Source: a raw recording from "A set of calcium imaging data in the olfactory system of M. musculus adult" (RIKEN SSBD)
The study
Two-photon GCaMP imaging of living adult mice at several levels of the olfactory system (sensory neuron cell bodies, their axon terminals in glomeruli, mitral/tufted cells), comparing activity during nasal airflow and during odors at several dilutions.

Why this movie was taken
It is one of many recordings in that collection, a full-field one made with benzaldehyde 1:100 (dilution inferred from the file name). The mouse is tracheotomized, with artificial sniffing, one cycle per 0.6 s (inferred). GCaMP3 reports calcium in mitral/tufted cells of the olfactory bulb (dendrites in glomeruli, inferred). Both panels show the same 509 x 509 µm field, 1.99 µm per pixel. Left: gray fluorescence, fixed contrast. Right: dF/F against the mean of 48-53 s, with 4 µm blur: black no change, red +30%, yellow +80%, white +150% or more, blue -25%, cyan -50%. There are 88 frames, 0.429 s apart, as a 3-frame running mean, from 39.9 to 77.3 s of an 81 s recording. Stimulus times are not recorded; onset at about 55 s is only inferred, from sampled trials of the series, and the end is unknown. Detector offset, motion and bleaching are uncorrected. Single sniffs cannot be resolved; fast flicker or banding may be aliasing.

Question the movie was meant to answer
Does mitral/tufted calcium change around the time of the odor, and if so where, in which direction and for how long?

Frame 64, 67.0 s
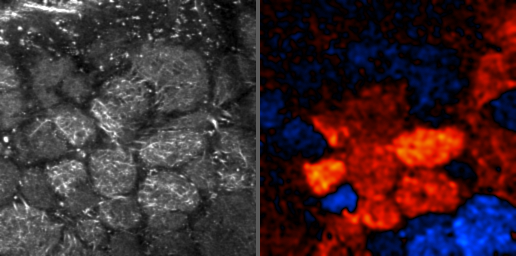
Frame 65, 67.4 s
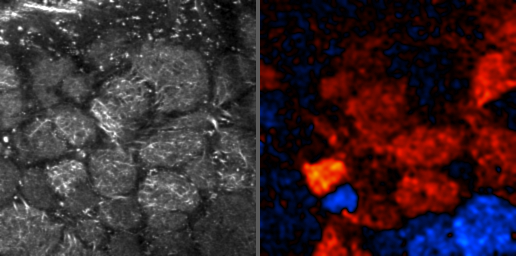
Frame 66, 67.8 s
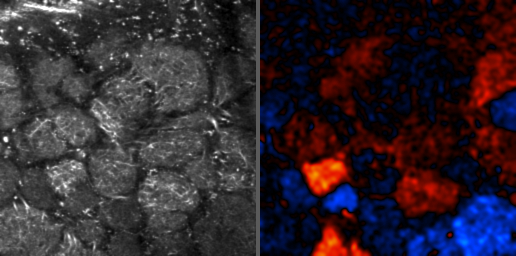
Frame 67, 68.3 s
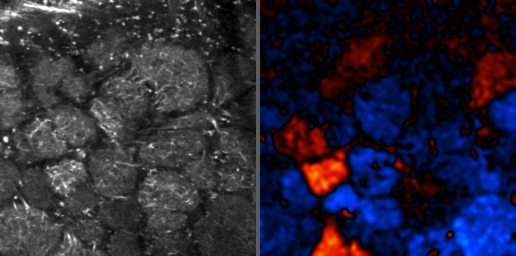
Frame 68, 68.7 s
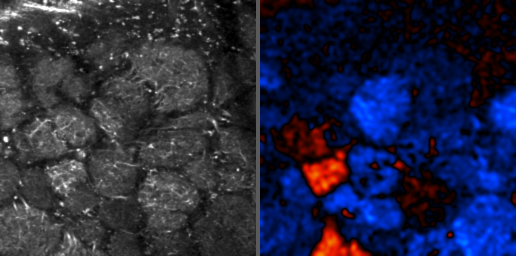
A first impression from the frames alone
A glomerular unit silent during most of the odor switches on as the main response collapses. Seen: after lying near reference from about 57 s, mitral/tufted calcium begins rising at 67.0 s. It reaches about +36% by 67.8-68.3 s, while several excited glomeruli lose their signal, then decays slowly to about +11% at 77.3 s. My notes record the same event in a second trial. Inference: this is an offset response. It could come from release from inhibition with rebound firing, a sensory offset response, or odor concentration falling through a range that favours a high-affinity receptor saturated or antagonised at 1:100. The last option is rarely considered, and it would make the offset map a low-dose map. Valve times are missing, so calling it odor offset is itself an inference.

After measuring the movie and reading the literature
Edge glomerulus lights up when odor responses end
In a mouse smelling benzaldehyde, one patch of output-neuron branches in the olfactory bulb changes little for about 12 seconds and then brightens within about a second, just as most of its responding neighbors dim, in both of the two trials examined.

What cannot be tested comes first. These two trials share one field, odor, dilution and apparent timing, with no valve record, blank, other duration or weaker dose. Odor offset is therefore inferred, and the cause is untested.

What is seen is firm. Mitral and tufted cells spread dendritic tufts inside glomeruli, where calcium reflects sensory drive and local inhibition. In 2 of 2 trials, most responding tissue brightens at about 55 s and dims at about 67-68 s, while one unit at the lower edge does nearly the opposite. It looks like a glomerulus cut by the frame edge, with thick processes that brighten themselves. In the main movie its core is at +1.5% during 59-66.7 s, +38% at 67.7-68.8 s and +14% at 76-77.3 s; in movie 6 at +7%, +50% and +14%. Masks chosen from the other trial, or from gray anatomy, give the same rise. Pre-odor steps never exceed 4%, drift is at most 0.25 pixel and no frame is repeated. Frame averaging blurs the timing by about a frame but cannot make a rise lasting many seconds, and the gray panel shows the rise without the dF/F map.

Several measurements narrow the reading. The unit is nearly, not fully, silent: it has a 7-9% bump at onset and sits at +7% in movie 6. My first argument that this is blur, a spatial anticorrelation, failed when confined to the unit. The unit is not alone: a second area rises at the same time in both trials but is ON-OFF in one of them, and a top-middle area rises briefly at both stimulus edges in both. Those brief edges raise the chance of a valve or airflow effect.

I favor an OFF response to the end of the stimulus (about 85% that the rise is tied to that event), through release from inhibition or rebound in the bulb (about 50%). Against this mechanism, no consistent dip during odor is seen, even after subtracting estimated haze. The low-dose receptor idea gets about 12%: slow decay and late rises elsewhere fit washout, but the top-middle area shows that an onset transient can be resolved here, and this unit has at most a weak one. A sensory OFF response also remains possible.

The nearest paper opened, PMC8474650, already reports rare OFF responses in mitral/tufted glomeruli, described as not seen in the input. What is new is one more example, repeated in two trials of one mouse. The source paper was not readable, so whether it shows this unit is unknown.

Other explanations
1) Falling odor concentration unmasks a high-affinity receptor blocked or saturated at 1:100 (about 12%). For: 5-8 s decay fits washout; a neighbor (x 63, y 176) goes from +38% before the collapse to +57% and +65% at 74-76 s; the lower-right glomerulus fires at onset, stays suppressed and passes above reference only at 74-77 s. Against: rising concentration at onset should give a matching transient. A top-middle area (about x 100, y 54) does show brief rises at both edges (+26% and +28% at onset, a step of about +12% and +15% at 67.4-68.3 s, then below reference), so such a transient is resolvable here, and the unit has at most a 7-9% bump. 
2) Valve or airflow transient (about 17%, raised). For: that same top-middle area changes briefly at both switch times, and three separate places rise at 67.4-68.3 s in both trials. Against: the unit's rise lasts many seconds, lacks a matching onset response, and the dark upper strip is flat (+1%). 
3) Sensory-neuron OFF response, e.g. inhibited by odor and rebounding (about 13%): no sensory movie of this field. 
4) Spontaneous activity (under 3%): same timing in 2 of 2 trials; pre-odor steps at most 0.043. 
5) Motion, focus, splice or display artefact (about 2%): checks. 
6) Loss of neighbors' out-of-focus light cannot make a rise, since it lowers total signal (inference).

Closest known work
Nearest: PMC8474650 (opened at passages). Two-photon imaging of mitral/tufted glomeruli: 2/500 glomerular measurements with an OFF response, 28/500 ON plus OFF, 2/500 OFF rise followed by suppression, 9/500 suppressed; described as dynamics not seen in the input. Same: OFF glomeruli beside ON glomeruli in the same trial. Left as new: only this instance, with this odor, preparation and stated repeat in two trials. 
PMC4219419 (opened at passages): mitral cells occasionally show off-responses, citing Davison and Katz 2007 and Kato 2012; single cells. PMC3578271 (opened at passages): juxtaglomerular OFF cells, proven with three odor durations, the control missing here. PMC6397952 (opened at passages): mitral/tufted sensitivity to concentration steps; most (46/49) follow the sign of the step, so mostly unlike this unit. PMC3610170 (opened at passages): apparent offset responses from sniff bursts in awake mice; artificial sniffing (inferred) makes that unlikely here. PMC8059884 (opened at passages): glutamate signals returning slowly to baseline after offset; no OFF-only pattern in the passages read. PMC5719977 (opened at passages): nothing on offset found. PMC7335155 (opened at passages): mixture antagonism in sensory neurons; not an offset effect.

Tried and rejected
Drift, repeated frames, saturation, display scaling; selection bias of the ROI (held-out mask and anatomy box give the same rise); neighbor spill as the source of the rise (ring +2% and +7% when the core is +38% and +50%). Withdrawn: the -0.84 local on/off correlation as evidence that the onset bump is spill, because neighbors drove it. Withdrawn: any lead of the unit over the neighbors' fall. 'Only one unit does this' is also rejected: a second area (x 45, y 138) rises in both trials (+12% and +20% step), but it is ON-OFF in movie 6 (+13% at onset) and not in main (0%), and the top-middle area rises briefly. Averaging: the 3-frame mean can blur timing by about one frame but cannot create a rise lasting many seconds. The reference window (48-53 s) cannot create it either, since the gray panel shows it. The single optical plane leaves depth and out-of-focus sources open, and the 77.3 s cutoff hides the return to reference.

